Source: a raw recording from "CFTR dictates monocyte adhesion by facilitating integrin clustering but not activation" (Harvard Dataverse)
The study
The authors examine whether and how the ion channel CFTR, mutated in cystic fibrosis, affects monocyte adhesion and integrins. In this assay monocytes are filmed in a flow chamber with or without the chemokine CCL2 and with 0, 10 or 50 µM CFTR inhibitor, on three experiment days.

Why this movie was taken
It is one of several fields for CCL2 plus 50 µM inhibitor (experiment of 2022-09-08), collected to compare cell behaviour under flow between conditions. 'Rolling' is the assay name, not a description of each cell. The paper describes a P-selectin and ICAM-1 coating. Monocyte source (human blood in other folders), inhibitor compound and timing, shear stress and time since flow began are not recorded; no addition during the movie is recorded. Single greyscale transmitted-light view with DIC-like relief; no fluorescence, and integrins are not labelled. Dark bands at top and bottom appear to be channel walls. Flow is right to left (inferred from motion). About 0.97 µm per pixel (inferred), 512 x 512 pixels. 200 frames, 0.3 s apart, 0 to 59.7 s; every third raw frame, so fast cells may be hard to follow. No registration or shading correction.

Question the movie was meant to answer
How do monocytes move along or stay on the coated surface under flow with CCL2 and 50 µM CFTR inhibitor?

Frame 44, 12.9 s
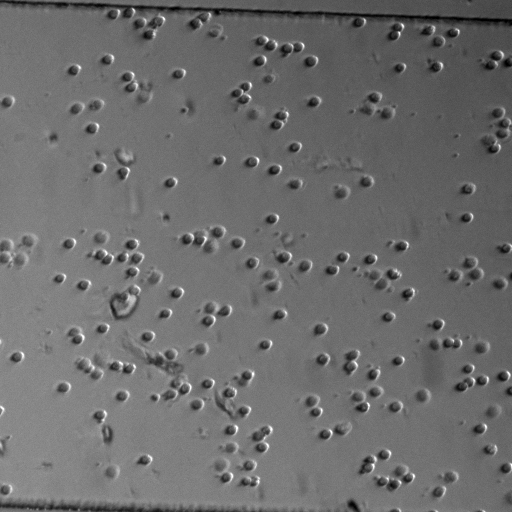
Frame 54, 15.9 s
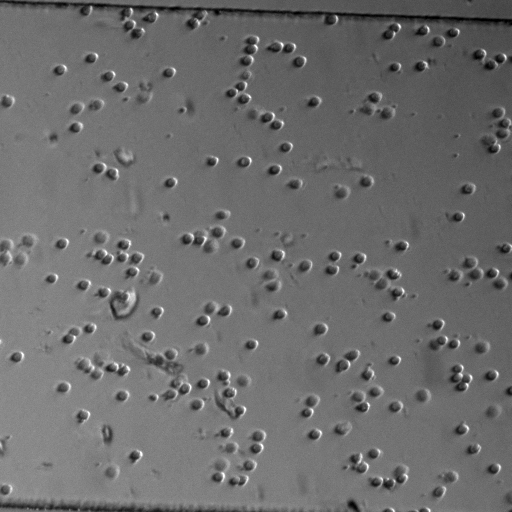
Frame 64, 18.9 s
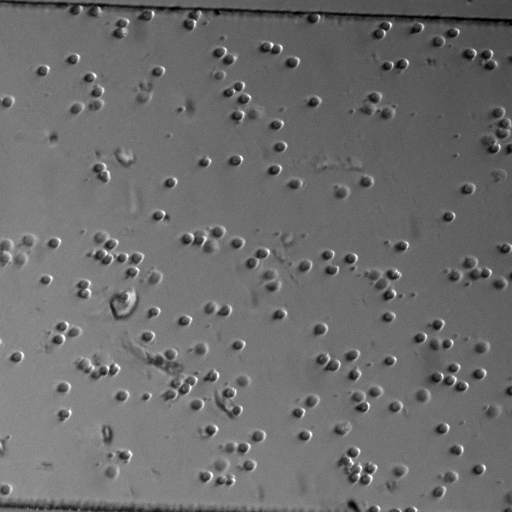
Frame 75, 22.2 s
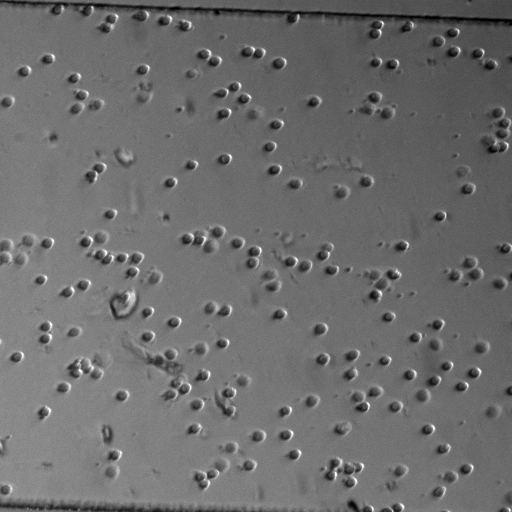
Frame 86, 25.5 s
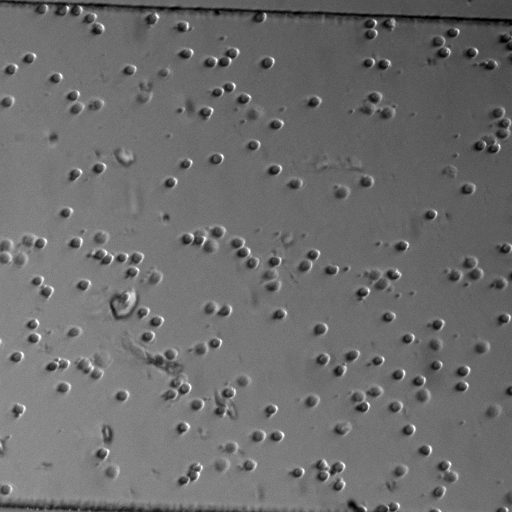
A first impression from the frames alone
Rough or bumpy rolling monocytes seem to leave small particles fixed on their tracks. Seen: a rough-edged monocyte rolls past the pale-cell cluster. From about 13.5–15.9 s, two small dots, later perhaps three, lie in a line upstream of it on the path it has just covered, and they stay there to the end. A second roller carries a bump at 12.9–15.3 s. From 16.8 s a dot stays at about that site as the cell moves on. I could not see equally clear dots at these sites in most earlier panels, although one faint dot may already be present near the first track at 4.2 s. Inference: the particles could be monocyte-bound platelets, blebs, or ends of membrane tethers torn off under rolling load. Established: rolling leukocytes pull membrane tethers, and platelets can ride on monocytes. If this is deposition, rollers are modifying the surface that later cells meet, and these cells may not be typical of pure monocyte adhesion. The notes do not describe it.

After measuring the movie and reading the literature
Rolling monocytes occasionally drop small particles behind them
One of the four dots examined really does come out from behind a rolling monocyte onto a spot that was empty before; the other three were already on the surface before the cells arrived.

The tests that went against the first reader come first. Of four dots at the two named sites, three (A, D and C) are present in frame 1. They look faint early because the stage, and probably the focus, shifts at frames 20-25. The second, bumpy roller left nothing at its site: C is in plain view before the cell arrives.

Dot B is different. Its corridor was empty through frame 28, and it separates from the trailing edge of the rough roller at frames 51-53. It remains to the end but is not strictly fixed: it creeps about 6 px downstream and slows, while a control dot stays within 0.1 px.

A search finds six candidate births in this movie, of which three are clean by eye, one weak and two rejected. Five of six lie beside a cell that was just there, against 10.3% of random open points. That supports a link with cells, although the detector also makes mistakes at cell rims. Events accepted by eye occur in two of five other movies, including one clean case with neither CCL2 nor inhibitor, so neither is required. Rates per condition cannot be compared.

What is seen is release of a particle at the rear of a rolling cell, in three clean events among about 200 cells in one minute, plus one in the vehicle movie. What is untested is what the particle is and why it lets go. A platelet is most likely; a monocyte remnant or picked-up debris remain open. The roller does not jump forward on release, unlike neutrophils when a load-bearing tether breaks. Its outline is no rougher than the field's, so the claim about rough cells is not supported. Disappearances are as common as births or commoner in the vehicle movie, so net modification of the surface is not shown. Exponential creep, which would suggest a stretching anchor, is clear in only two of seven events examined, and at least one free particle also decelerates.

The data processing could not easily have made B: the frames are single, unaveraged exposures in one transmitted-light view, no projection was used to identify it, and registration there is below 0.1 px. Sampling every third raw frame could hide a fast particle arriving beneath the cell. The two-dimensional view cannot show whether B was attached.

Pieces left by rolling neutrophils are already described (PMC8230032); only the monocyte setting and compact particle are new. The source article could not be opened and its record does not mention this.

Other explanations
1. Old dots uncovered by rollers and sharpened by the early focus change: correct for 3 of 4 dots (A, C, D). For B 0.03: corridor empty f1-28.
2. Monocyte remnant (torn tether, bleb, ENDS-like piece): about 0.2. For: emerges at the rear. Against: a compact dot of a few um, and no forward jump of the roller at release (3.18 px/s before, 3.06 after).
3. Surface debris picked up and dropped: about 0.2. Dot A stayed, and no other dot was lost from the visible track x 413-460, so pickup would have to be earlier.
4. Independent particle arriving unseen under the cell: about 0.1. Free particles do move and stop in these movies, and frames are 0.3 s apart; against, 5 of 6 births beside cells versus 10.3% expected.
5. No net deposition: the time-reversed detector gives 5 disappearances (2 near cells) against 6 births (5 near) in the main movie, but 15 (8 near) against 6 (6 near) in vehicle. Exchange or displacement is as good a description as deposition.

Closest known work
Nearest: PMC8230032 (opened), review: tethers of rolling neutrophils can break between anchor and body and leave pieces (ENDS). Same: a rolling leukocyte leaves material on the surface. Differs: neutrophils, labelled thin tubes. Left as new: only unlabelled compact particles behind rolling monocytes on this coating.
PMC4928115 (opened): neutrophils on P-selectin; tethers 2-30 um; jump on breaking; 'grape-like structures' on some tethers. Same coating molecule; no left-behind particles in the passages read.
PMC13385270 (opened): platelets leave integrin-rich tethers on leukocytes or endothelium. Related platelet-material transfer, in the other direction.
PMC3656870 (not opened; abstract): membrane tethers of THP-1 cells on VCAM-1; no deposits in the abstract.
Lead from memory, not found by search: leukocyte fragments on venules supporting secondary capture.

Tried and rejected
Drift and duplicate frames: no duplicates; drift only in f1-25, corrected. Strict detector failed on B and was loosened. Most automatic births in CCL2 Rolling 2 and CCL2+50 uM Rolling 2 were gaps between touching cells or cell rims, rejected by eye without blinding, so raw counts per condition are not used. A collapsed pale ghost (294,158) and a dot beside stationary cells around the focus change (490,126) were rejected in the main movie. Creep as a general signature: rejected (2 of 7; free particles also decelerate). Creep is still unusual for old dots: in the same window most of 36 open dots moved under 2 px, and several of the 8 larger values are tracks captured by passing objects. Roller jump at release: not seen. Roughness by solidity: not distinctive.

